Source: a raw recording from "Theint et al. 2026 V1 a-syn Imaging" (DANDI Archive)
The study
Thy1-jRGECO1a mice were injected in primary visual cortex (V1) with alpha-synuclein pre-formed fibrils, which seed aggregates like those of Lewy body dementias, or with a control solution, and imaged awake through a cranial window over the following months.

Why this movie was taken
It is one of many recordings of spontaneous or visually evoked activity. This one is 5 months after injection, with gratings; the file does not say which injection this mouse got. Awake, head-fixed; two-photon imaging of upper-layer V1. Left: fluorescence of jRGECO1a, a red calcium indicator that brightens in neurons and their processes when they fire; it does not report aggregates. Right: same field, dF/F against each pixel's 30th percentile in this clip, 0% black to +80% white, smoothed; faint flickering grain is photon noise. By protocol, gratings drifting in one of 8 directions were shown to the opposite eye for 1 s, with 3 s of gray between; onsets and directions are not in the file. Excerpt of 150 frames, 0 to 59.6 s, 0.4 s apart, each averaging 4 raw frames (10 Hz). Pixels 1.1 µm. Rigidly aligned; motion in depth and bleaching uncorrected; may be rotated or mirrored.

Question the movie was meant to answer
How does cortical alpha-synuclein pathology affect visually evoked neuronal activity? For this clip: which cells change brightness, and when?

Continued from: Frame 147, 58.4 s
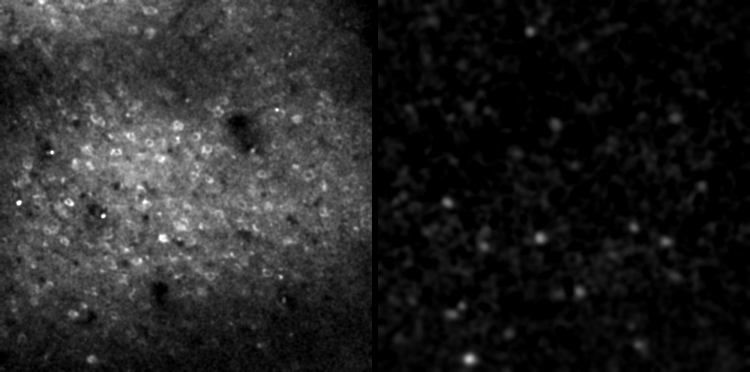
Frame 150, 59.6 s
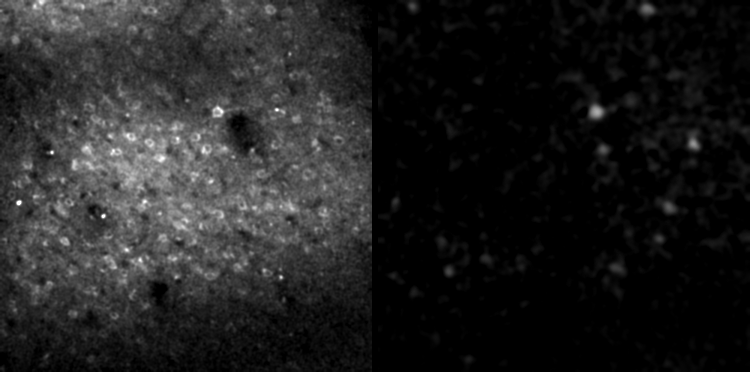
The network's response breaks up unevenly and is followed by another trough. At 58.8 s neuropil and the cell low in the dense band fall, yet the lower-margin neuron stays bright, while a soma at the dense band's upper edge and one beyond the vessel gap brighten. These opposite changes suggest that some bursts were ending as others began or continued.

At 59.2 s nearly all dF/F disappears in one step, leaving only a trace in the lower-margin neuron. The rings and constant spots stay sharp and keep their brightness, so the loss is probably a real fall in activity, as after earlier responses: bursts end and the neuropil's shared drive is briefly withdrawn or inhibited, although some firing too weak to see may continue.

By 59.6 s a soma beside the vessel gap is strongly raised, its ring much brighter, and another beyond the gap joins it. Both have probably just fired, spontaneously, since the beat has passed. Signal recovers mainly on that side of the field. The 4 s rhythm and the return of cell sets after 32 s support grating responses across this clip, but an effect of alpha-synuclein cannot be established from it.

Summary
Upper-layer V1 pyramidal neurons signal through sparse, brief bursts: spiking admits calcium, jRGECO1a brightens, and the signal falls as calcium is cleared, with a half-decay of about 0.1 to 0.2 s in Thy1-jRGECO1a V1 (PMC6181368). Joint responses begin about every 4 s, at 2.0, 6.0, 10.0 s and on to 58.0 s. One soma above the dense band joins all fifteen, while its partners change from beat to beat and return after 32 s. Isolated bursts fall between beats, such as those at 16.0, 20.0 to 20.4, 28.8, 36.8, 44.8 and 56.0 s. Two larger surges, at 9.2 to 12.0 and 40.0 to 42.8 s, begin before a beat is due and include depth shifts, so cells seen only at 11.2 to 11.6 s are uncertain. About 1.2 s after most response onsets, neuropil drops across the field (3.2, 15.2, 19.2, 27.2, 43.2, 59.2 s and others). The image plane and constant spots do not change at these drops, so they are probably real falls in activity, not motion.

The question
Largely answered for this clip: cells change brightness on the 4 s grating cycle. Of 201 active sites, 31 follow a 4 s cycle clearly, against none at neighbouring periods and none of 200 in the same mouse's spontaneous recording. Response patterns eight cycles apart correlate at 0.36 on average, more than in any of 2,000 shuffles, as expected if eight directions repeat in a fixed order. Stimulus records would be needed to name the directions and confirm the onsets. The clearest cells are the soma above the dense band (every beat), the lower-margin cell (most beats), the neuron past the vessel gap (strongest at 18.0, 30.0 and 50.0 s) and the upper-edge soma (14.4 and 46.4 s). The effect of alpha-synuclein is not answered at all: treatment and aggregates are not recorded here, and one animal cannot give a comparison.

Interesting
1. The neuron below the large vessel fires strongly at 9.2 to 12.0 and 40.0 to 42.8 s, starting 0.8 and 2 s before the beat, and the cells active with it at 9.2 s recur at 40.0 s (pattern correlation 0.59). Both episodes precede the largest neuropil rises and the depth shifts. This group may follow movement or arousal rather than gratings; in other work locomotion raises V1 pyramidal responses (PMC5030095). Recurrence is fairly certain; its cause is not. Running and pupil records would test it.

2. Neuropil falls after the response in most cycles, by about 10% of its fluorescence, while constant spots hold. It could be inhibition recruited by the grating, or loss of drive at its end. Some troughs (13.2, 48.8 s) are off the beat, and spontaneous recordings in this dataset also show dips without the 4 s rhythm, so the circuit can produce them unaided. Confidence that they are not motion is good; the mechanism is a guess. Imaging interneurons, or varying grating duration, would separate these.

3. Compact spots stay bright without firing-like transients, and two lie beside dark, vessel-like gaps. jRGECO1a is known to accumulate in lysosomes in Thy1 lines (PMC6181368), so trapped indicator is the likeliest identity, with lipofuscin, perhaps in perivascular cells, as an alternative. Which applies here is a guess. Spectral imaging, then matched histology for lysosomes, macrophages and phosphorylated alpha-synuclein, could identify them.

